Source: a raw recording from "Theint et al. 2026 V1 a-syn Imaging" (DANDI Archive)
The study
Lewy body dementias involve alpha-synuclein aggregates in cortical neurons and impaired visual perception. Thy1-jRGECO1a mice received alpha-synuclein pre-formed fibrils, which seed aggregates, or a control solution in primary visual cortex (V1), and were imaged awake through a cranial window over the following months.

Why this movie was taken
It is one of many recordings collected to compare spontaneous and visually evoked activity between groups and over time. Mouse 305, awake and head-fixed, faces a black screen 3 months after injection; the file does not say which injection it had. Two-photon imaging of upper-layer V1. Left: fluorescence of the red calcium indicator jRGECO1a, brighter when neurons and their processes fire; it does not report aggregates. Right: same field, dF/F against each pixel's 30th percentile in this clip, 0% (black) to +60% (white); faint flickering grain is photon noise. The clip is a 59.6 s excerpt (raw frames 672-1271 of 3000, 10 Hz), 4 averaged per frame, about 0.4 s apart; 1.1 µm per pixel. Frames were rigidly aligned (shifts up to 16 raw px); motion in depth remains and bleaching is uncorrected. Smoothing and averaging limit fine and fast detail.

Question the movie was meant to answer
What spontaneous calcium activity, if any, occurs in this field without a visual stimulus, where and when?

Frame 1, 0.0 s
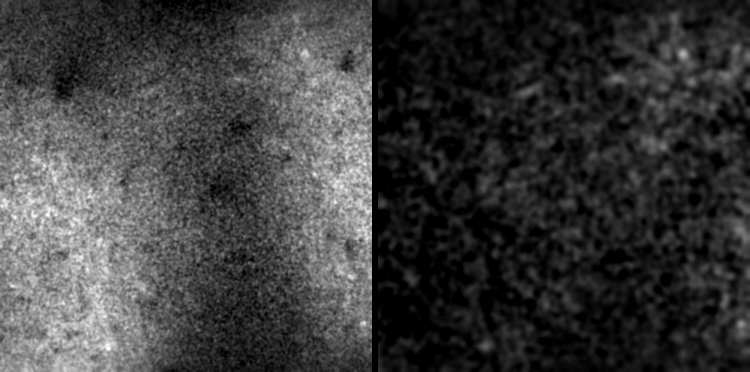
Upper-layer V1 is a dense mesh of pyramidal-cell dendrites, axons and synapses, threaded with blood vessels and dotted with cell bodies. In Thy1-jRGECO1a lines the indicator sits mainly in glutamatergic pyramidal neurons. When they spike, calcium enters through voltage-gated channels and binds jRGECO1a, which brightens quickly; once spiking stops, the somatic signal halves within about 0.1 to 0.2 s in V1 of anaesthetised mice of four such lines (PMC6181368). A brief burst can therefore be over between two frames here. Even facing a black screen, an awake cortex stays active: recurrent and thalamic input, arousal and movement can recruit single cells or whole stretches of neuropil. The recording asks how much of this activity occurs here three months after injection; it cannot show aggregates or tell us which injection this mouse had.

At the start the network is close to its resting level. Most of the tissue sits near baseline dF/F, with only a weak, patchy elevation in the neuropil on one side of the field. It includes one compact bright spot on the scale of a cell body, so a single neuron may already be firing. The diffuse resting fluorescence suggests mostly neuropil; the dim band between two brighter territories is probably shadowed by an overlying vessel, and the small dark patches may be vessels or unlabelled cells.

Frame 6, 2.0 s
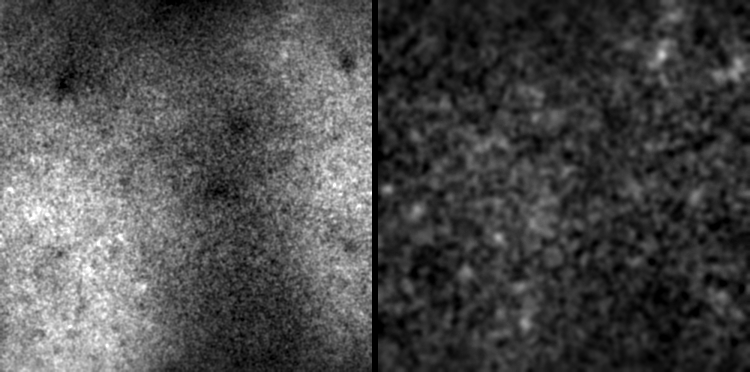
Single compact structures flash briefly and one after another, followed by a faint rise in most of the neuropil. The spot noted at the start brightens sharply at 0.4 s and is nearly gone by 0.8 s, when a different spot flares at the edge of the dim band and fades by 1.2 s. Each is roughly 10 µm across, the size of a small pyramidal cell body and wider than a dendrite. Their separate timing fits sparse, independent firing, with calcium entering the soma during a few spikes. Loss of the signal within one frame is what a short burst should give, because the somatic signal halves in under 0.2 s in Thy1-jRGECO1a mice (PMC6181368). A slip out of focus as the brain moves in depth remains possible.

By 1.2 s the field is back near baseline. A weak patch then reappears around the first spot at 1.6 s, and at 2.0 s much of the tissue lifts slightly, with several brighter points. This could be the start of shared synaptic and dendritic activity, but one frame cannot exclude a focus shift.

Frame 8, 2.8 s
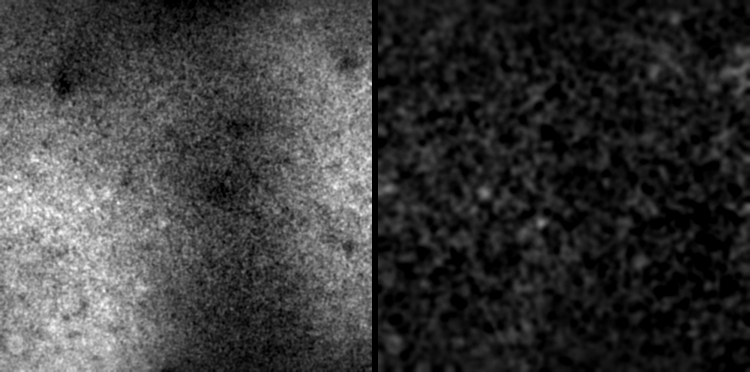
The shared lift in the neuropil proves brief: it persists at 2.4 s, mainly in the larger bright territory and the adjoining part of the dim band, while the opposite side already sinks, and by 2.8 s nearly the whole field is back at or below baseline. A weak wave of synaptic and dendritic calcium could do this, since small inputs load little calcium and clear within a second. But the fine texture of the resting fluorescence also changes and a small dark profile blurs, so a shift in depth probably explains part of it.

Among the small structures, one in the larger bright territory stays raised at 2.0 and 2.4 s and is gone by 2.8 s, and the patch near the far edge fades more slowly. These are the better candidates for real transients in a process or small cell body. Two other faint points at 2.8 s are too brief to judge. No cell body clearly fires.

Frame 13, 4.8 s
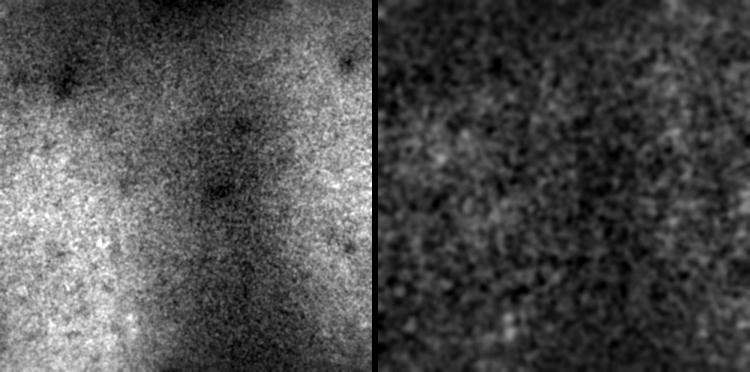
Single neurons keep firing sparsely, and one of them fires for the second time. The structure beside the dim band that flared at 0.8 s returns at the same place, rising at 2.8 s, peaking at 3.2 s and leaving only a trace by 3.6 s. Two separate rises and falls in place fit repeated short bursts in one cell body, roughly 12 µm wide, better than noise or a passing fibre. Two others on the opposite side brighten at 3.2 s; one of them was also bright at 2.0 s. At 3.6 s the neuropil of the larger bright territory lifts locally with several small points, perhaps shared input to neighbouring dendrites.

At 4.0 s nearly the whole field falls below baseline, and the dark profiles soften. Calcium clearance would not dim active and quiet tissue together, so the brain probably shifted in depth. One spot still flares at 4.4 s and is gone by 4.8 s, probably another short burst. The broad lift at 4.8 s may be largely refocusing, with some neuropil activity possible.

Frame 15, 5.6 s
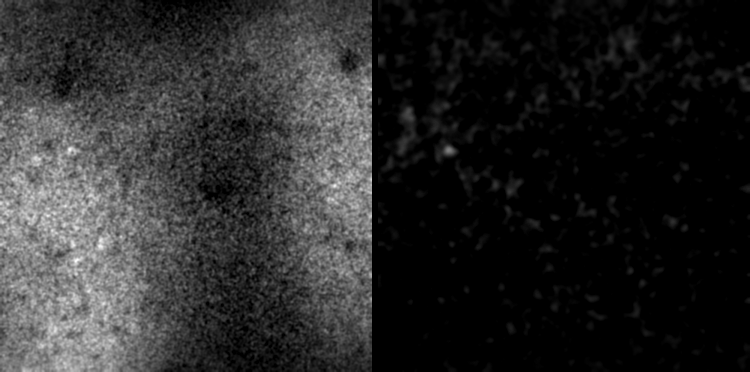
At least three neurons in the larger bright territory, and probably a fourth at the far edge, become active within the same 0.4 s, the clearest co-activation so far. At 5.2 s the brightest reaches the top of the dF/F scale, while the surrounding neuropil rises only slightly. The brightest is roughly 13 µm wide, which fits calcium entry during spikes in a pyramidal cell body; a dendrite cut end-on would be only a few micrometres wide. Shared input or arousal could recruit them together, but one coincidence cannot show they are connected. One lies where a structure was already visible at rest; the edge spot adjoins a profile that darkens, so movement may contribute there.

At 5.6 s nearly the whole field drops below baseline and the dark profiles soften, again pointing to a shift in depth. The brightest cell still glows at the same place, which supports a real transient with renewed or continuing spikes. How fast the others cleared cannot be judged through this shift.

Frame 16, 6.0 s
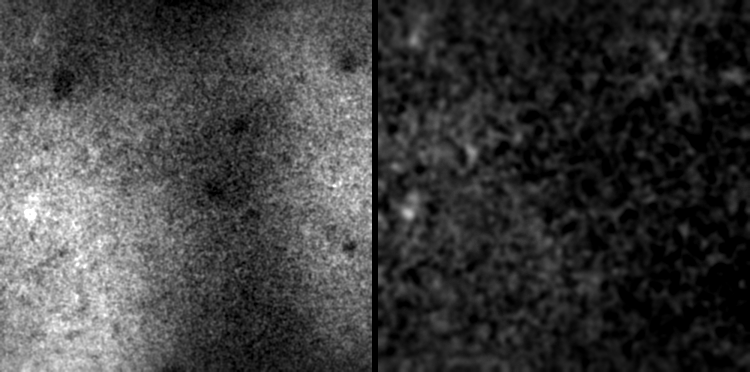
Activity passes to different neurons. The one that fired most strongly at 5.2 s has lost its signal by 6.0 s, so it has probably stopped spiking and cleared its calcium. A pair of touching bright points, deeper inside the larger bright territory and silent at 5.6 s, now stands out in both resting fluorescence and dF/F. The brighter member lies on a ring-shaped resting profile about 10 µm across. That is the expected look of a pyramidal cell body, because jRGECO1a carries a nuclear export sequence (PMC4846379), and the pair is probably two adjoining somata. A weaker structure also appears close to where the earlier one faded, about 25 µm away; the dark profiles have hardly moved sideways, so it is probably a separate cell.

Those profiles have sharpened and most of the field has returned toward baseline, which suggests that the tissue has come back into focus. Refocusing could therefore have revealed the pair rather than firing; a decay in place would favour firing. The neuropil around it is slightly raised compared with the opposite side, perhaps weak local input.

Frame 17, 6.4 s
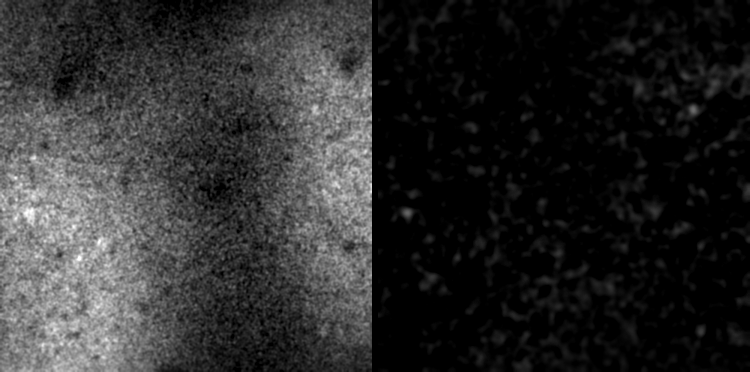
The brighter cell of the touching pair may still be active, while its neighbour fades. Its dF/F at 6.4 s is well below the 6.0 s level, but the neuropil around it falls just as much, so the cell stands out from its surroundings at least as clearly as before. Its dimming therefore follows the whole field and does not report calcium clearance, and neither continued spiking nor refocusing can be favoured from this frame.

Most of the larger bright territory and the dim band fall below baseline together, the dark profile near the far edge smears and other small profiles fade. Calcium clearance would not darken quiet tissue, so the brain has probably shifted in depth again; the loss of the other weak structures cannot be read as their activity ending.

The neuropil across the dim band falls less, and one small structure there brightens faintly, perhaps a cell firing or one brought into focus.

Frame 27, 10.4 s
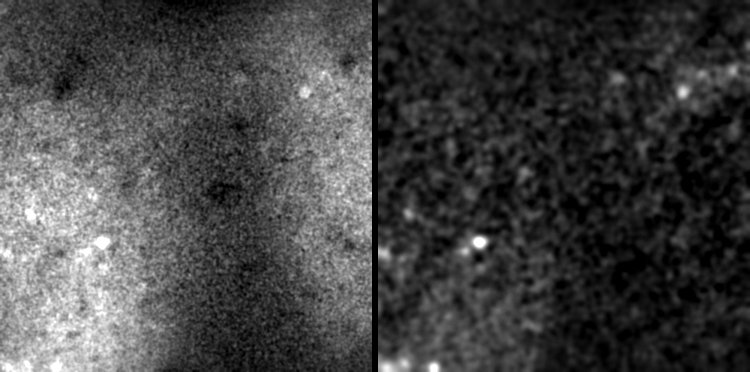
Two neurons about 280 µm apart, one in the larger bright territory and one across the dim band, switch on together at 10.0 s, and a wider group joins them at 10.4 s. The cell in the larger territory was faint through 9.6 s. It is clearly raised at 10.0 s and at the top of the dF/F scale at 10.4 s beside a weaker neighbour, far above nearby tissue, as expected for calcium entry during a strong burst of spikes. It occupies the place of one of the cells that fired at 5.2 s. Its distant partner is already strongly raised at 10.0 s, and others glow along the territory's edge at 10.4 s. Shared input or arousal could recruit them all. Dark profiles on the opposite side soften as these structures sharpen, so a depth shift may have revealed some.

Before that, activity was sparse. A small structure across the dim band peaked at 6.8 s. At 7.2 s the neuropil there rose weakly, with brighter points near the far edge, and had mostly sunk by 8.4 s. A cell at the lower far edge stayed bright from 8.8 to 9.6 s, a better transient candidate.

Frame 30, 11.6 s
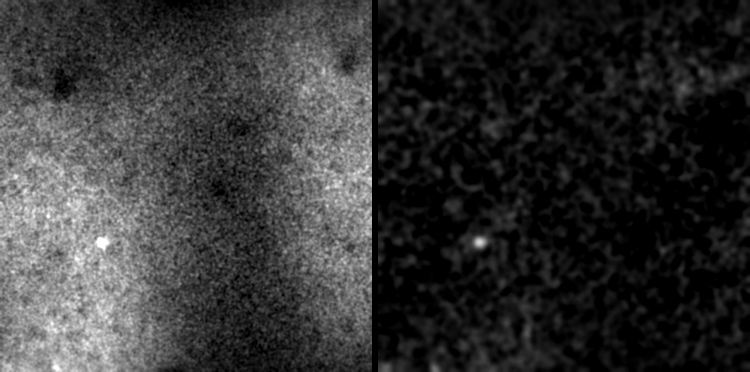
The strongest neuron from 10.4 s keeps firing. It stays at the top of the dF/F scale at 10.8 s and is still clearly raised at 11.6 s. Its dF/F slips a little, but only as far as the neuropil around it does, so its own calcium shows no clear decay. In Thy1-jRGECO1a mice the somatic signal halves in under 0.2 s after firing ends (PMC6181368), so a signal held for more than a second points to repeated spikes rather than one burst being cleared. The structure is about 12 to 15 µm across, the size of a pyramidal cell body. A short streak, roughly 20 µm long, runs from it at 10.8 and 11.2 s and could be a proximal dendrite filling with calcium or an elongated neighbour.

The other co-active structures diverge: the one across the dim band is almost gone by 10.8 s, while those at the territory's edge fade more slowly. A separate structure flashes at 10.8 s. The neuropil sinks widely, so movement in depth may have shortened some of these signals.

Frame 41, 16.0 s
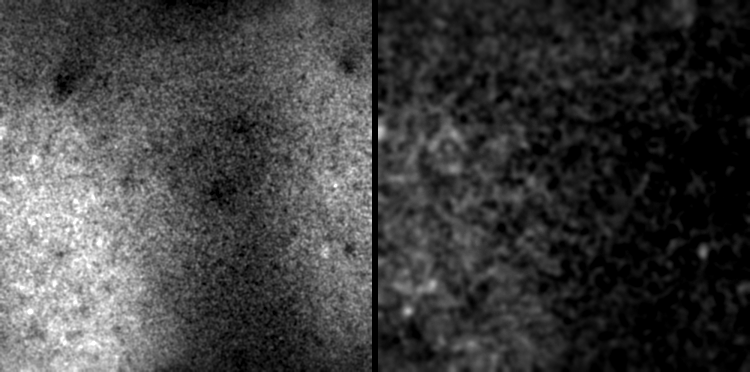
The strongest neuron stays active for almost 4 s. It is back at the top of the dF/F scale at 12.0 s and stays bright at 12.4 s while most tissue sinks. At 12.8 s the whole field dims steeply, yet the cell keeps its full contrast against the neuropil, and it remains clearly raised through 13.6 s. Indicator decay alone could not hold the signal this long, so the cell is probably firing in repeated bursts; the dip at 13.2 s may be movement in depth. The partner across the dim band, which rose with it at 10.0 s, glows again weakly at 13.2 and 13.6 s. By 14.4 s the cell's dF/F is lost as nearly the whole field falls below baseline, and only a trace returns with the tissue at 15.2 s, so its firing had largely ended.

At 16.0 s the neuropil of the larger bright territory lifts, extending into the dim band, with several brighter small structures. Shared input to neighbouring dendrites could do this, but the opposite side sinks, so a tilt in focus could contribute. One structure there nevertheless brightens locally, perhaps separate firing.

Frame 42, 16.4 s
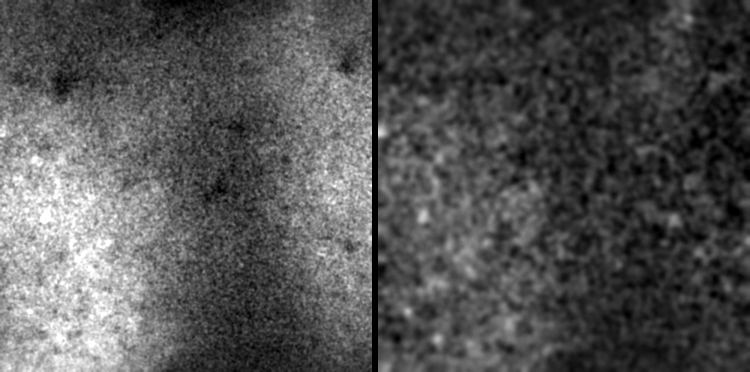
The neuropil lift continues and spreads: the larger bright territory and the adjoining dim band rise further, and the opposite side, which was sinking at 16.0 s, now recovers to slightly above baseline. Because both sides rise together, the tilt in focus I suggested cannot be the whole explanation. Shared synaptic input or a change in arousal, loading modest calcium into many dendrites and axons, fits a diffuse rise without sharp borders. However, the fine resting texture has changed and one small dark profile has softened, so a new focal depth could still contribute.

Within this background, a compact structure in the larger bright territory, not raised at 16.0 s, now stands out in both resting fluorescence and dF/F, probably a process or small cell body filling with calcium after spikes. The structure that brightened locally at 16.0 s dims but stays in place, which modestly favours a real transient. The edge structure also remains raised.

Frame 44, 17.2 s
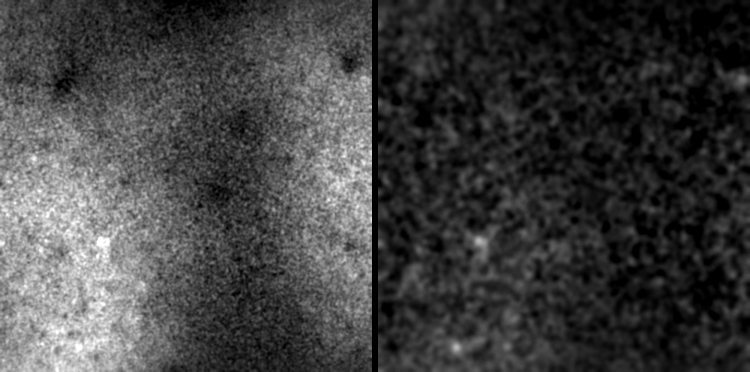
The shared neuropil lift ends in about 0.8 s, and one neuron begins a second active bout. At 16.8 s the larger bright territory and dim band are still raised while the opposite side sinks, and by 17.2 s most of the field is well below the peak. Weak, shared synaptic calcium could clear this quickly, but the dark profiles change sharpness at each step, so movement in depth probably contributes to the fall.

The compact structure that brightened at 16.4 s is gone by 16.8 s, as is the edge structure. Such speed is compatible with short firing in these mice, though a slip in depth would look the same. Different points stand out at 16.8 s and have mostly vanished at 17.2 s. By then the cell that was active from 10.0 to 13.6 s brightens again, at the same place in the larger territory near the dim band. It rises against the falling neuropil in both resting fluorescence and dF/F, with a faint tail that may be a dendrite. Renewed spiking in this one cell is the simplest reading.

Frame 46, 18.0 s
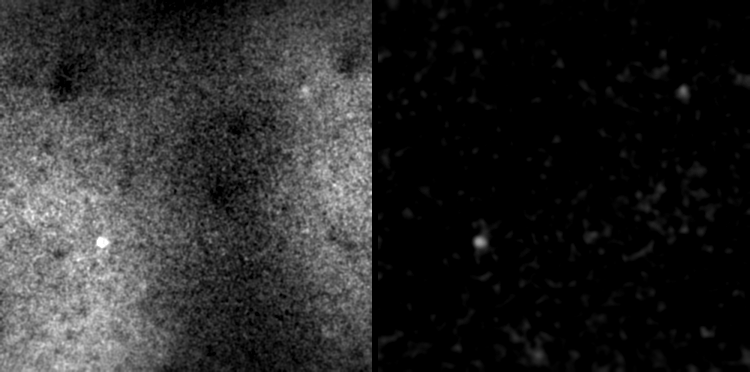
The neuron near the dim band, the same cell that fired for almost 4 s from 10.0 s, is clearly firing again. Its dF/F climbs from a moderate rise at 17.2 s to the top of the scale at 17.6 s, while the tissue around it sinks, and at 18.0 s it still glows in the same place. Calcium entering this cell body during a renewed burst of spikes gives such a local rise, and a short streak beside it at 17.6 s could be a dendrite.

Across the dim band, a second neuron appears at 17.6 s and holds at 18.0 s. It is the cell that rose together with the first one at 10.0 s and glowed weakly with it at 13.2 s, so their pairing is less likely to be chance; shared input or a common arousal signal could drive both. A third structure, deep in the larger territory, and one at the far edge brighten at 17.6 s and lose their dF/F at 18.0 s.

At 18.0 s nearly the whole field drops below baseline and the dark profiles change shape, so the brain has probably shifted in depth again. The first cell keeps its contrast against its neuropil, so its dimming does not show that firing has stopped.

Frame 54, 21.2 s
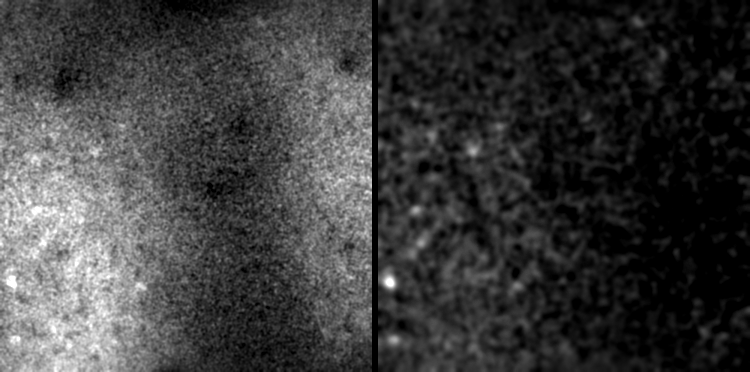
Firing passes from the cell near the dim band to several others, some of which stay active for seconds. That cell weakens at 18.4 s and has lost its dF/F signal by 19.2 s, although the surrounding tissue recovers, so its second bout has ended. A short streak at 18.4 s points from it toward a second cell, which fades over about 1.6 s; they could share a process, but the link is too brief to establish that. The paired cell across the dim band is lost by 18.4 s. A cell at the upper far edge stands out through most frames up to 20.4 s, a bout of about 3 s that needs repeated spiking.

A small cluster on the opposite side brightens at 20.8 s and is nearly gone by 21.2 s. At the outer margin of the larger territory, a cell faint at 20.8 s reaches the top of the scale at 21.2 s, while another about 60 µm away has been active since about 20.0 s and stays raised. The neuropil around them lifts with several points, perhaps shared input. The opposite side sinks, so tilt or movement in depth may contribute.

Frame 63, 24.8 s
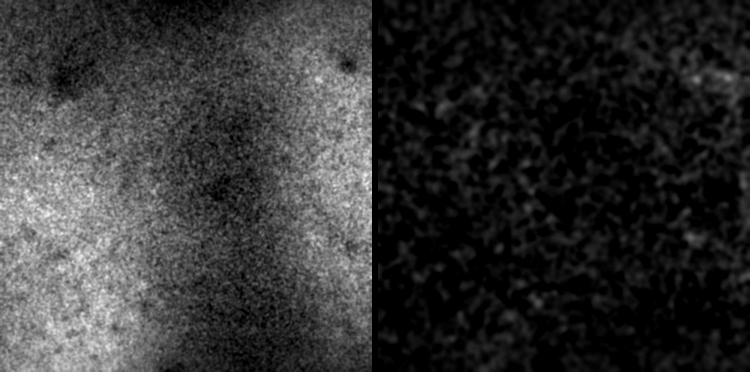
Co-activation in the larger bright territory peaks at 21.6 s, when four neurons glow clearly and a fifth weakly while the neuropil lifts on both sides of the dim band. The opposite side, sinking at 21.2 s, rises with the rest, so tilt alone cannot explain the lift; shared input or arousal could drive it.

The cells then go their separate ways. The outer-margin cell dips at 22.0 s, is strong again at 22.4 s, is lost at 23.2 s and returns at 23.6 s. Two cells nearer the territory's upper border do the reverse: raised at 21.6 s, absent at 22.4 s, back strongly at 23.2 s and largely gone by 23.6 s. Because the signal can halve in under 0.2 s in these mice (PMC6181368), renewed bursts in separate cells could switch this fast. Cells at different depths passing through focus remain an alternative.

The neuropil lifts weakly at 23.6 and 24.0 s, and two cells on the opposite side flash at 24.4 s. By 24.8 s most tissue is below baseline and a dark profile smears, probably another depth shift, leaving only weak points on the opposite side.

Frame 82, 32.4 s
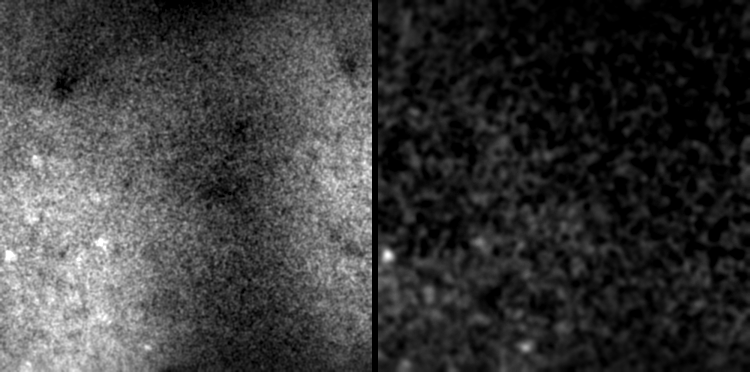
Individual neurons keep flashing throughout this interval. At 25.2 s the outer-margin cell that was active from 20.8 s fires again, and the neuropil in the upper part of the opposite side lifts. A cell there reaches the top of the scale at 25.6 s. At 26.0 s nearly all the tissue is at or below baseline. At 27.2 s another cell glows near the lower far margin and is gone by 28.0 s, when the 25.6 s cell fires a second time at the same place. At 29.2 s the cell that was brightest at 5.2 s fires again.

The neuropil lifts diffusely across the upper field and dim band at 28.8 s, mainly on the opposite side at 30.0 s, and has subsided by 31.2 s. Shared synaptic input or arousal could load dendrites this way. However, the 30.0 s lift stops along a nearly straight border while the larger territory sinks, so tilt or a shifting vessel shadow probably contributes. The fine resting texture also begins to change lastingly, which suggests a slow drift in depth.

At 32.4 s a different cell at the outer margin, about 30 µm from the earlier one, reaches the top of the scale, with weaker ones nearby; firing is likely.

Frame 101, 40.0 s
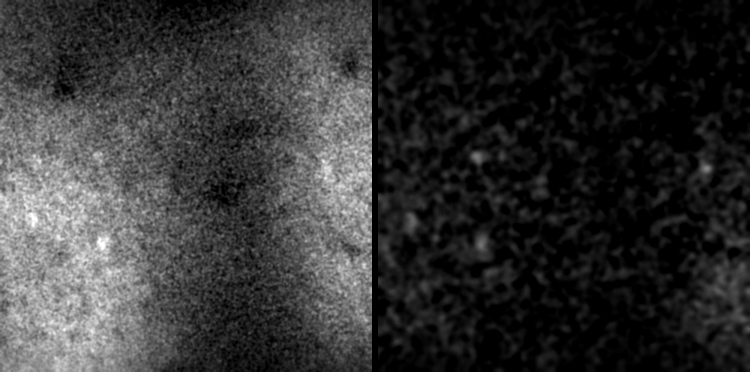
The field falls quiet, then the neuron near the dim band that was active at 10.0 to 13.6 s and 17.2 to 18.4 s begins another strong bout. It rises at 39.2 s, reaches the top of the dF/F scale at 39.6 s and has dropped to a moderate level by 40.0 s. The neuropil around it barely changes, so calcium entry during spikes in this cell body is far more likely than refocusing.

Before that, activity was weak. The cell that peaked at the outer margin at 32.4 s has lost its signal by 33.2 s, before the general dimming at 33.6 s, so its burst had probably ended. The neuropil of the larger bright territory lifts diffusely at 35.2 s, is still partly raised at 36.0 s and has subsided by 37.6 s. By 38.8 s the opposite side and dim band are slightly raised while that territory sinks. Shared synaptic input could move between areas, but this see-saw also fits a tilt in focus.

At the lower far edge of the opposite side, a cell bright at 37.6 s persists at 38.8 s with a diffuse rise around it. At 40.0 s two more structures in the larger territory and one opposite glow moderately beside the strong cell.

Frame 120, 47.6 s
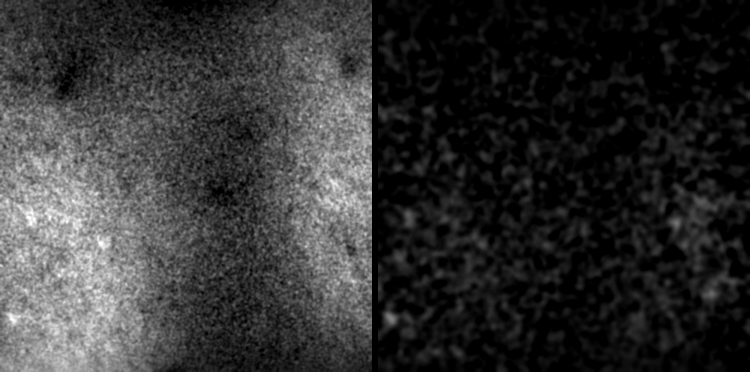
A brief, widespread co-activation crosses both territories, while the recurring neuron near the dim band fires in a long, interrupted bout. At 41.2 s the neuropil rises across most of the field and several cells light up. At 41.6 s five stand out together: one toward the upper border of the larger territory, one beside the dim band and three on the opposite side, including the cell that fired at 25.6 and 28.0 s. Arousal or shared input could load calcium into many neurons and dendrites this way. A tilt alone would not raise both sides, but many fine points sharpen in the resting fluorescence, so a new focal depth may add to the effect. By 42.4 s those cells are lost while a weaker diffuse lift remains, and by 44.0 s most tissue is near or below baseline.

The recurring cell falls silent by 42.0 s, returns at 43.2 s and stays raised in most frames through 47.2 s, strongest at 46.8 s. It stands well above its neuropil with only short dips, so repeated bursts fit better than occasional refocusing. A cell on the opposite side flashes at 45.6 s, and one at the larger territory's outer margin brightens at 47.6 s, perhaps firing separately.

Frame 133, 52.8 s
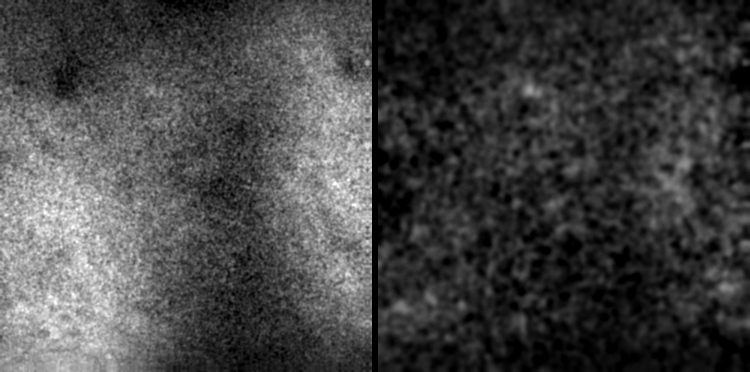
Two neurons about 30 µm apart in the larger bright territory fire together, and then only one fires again. At 48.4 s the recurring cell near the dim band, already active at 48.0 s, and a neighbour are both near the top of the dF/F scale, far above the neuropil around them. The neighbour sits on a ring-shaped resting profile, so both are probably pyramidal cell bodies; shared input or chance could explain the timing. By 49.2 s the neighbour stays weakly raised while the recurring cell has lost its dF/F signal. The neighbour peaks again at 51.2 and 51.6 s against falling tissue, without its partner, and fades into a local neuropil lift at 52.0 s. A second bout fits this better than one common refocusing, though separate depths could matter.

The cell at the outer margin that brightened at 47.6 s glows again at 50.4 s and weakens by 51.2 s, while one on the opposite side, brighter at 48.4 s, fades by 49.2 s.

At 52.8 s the neuropil lifts over much of the field, strongest on the opposite side. Arousal or shared input could do this, but blurred points and disturbed edges indicate movement, which probably contributes.

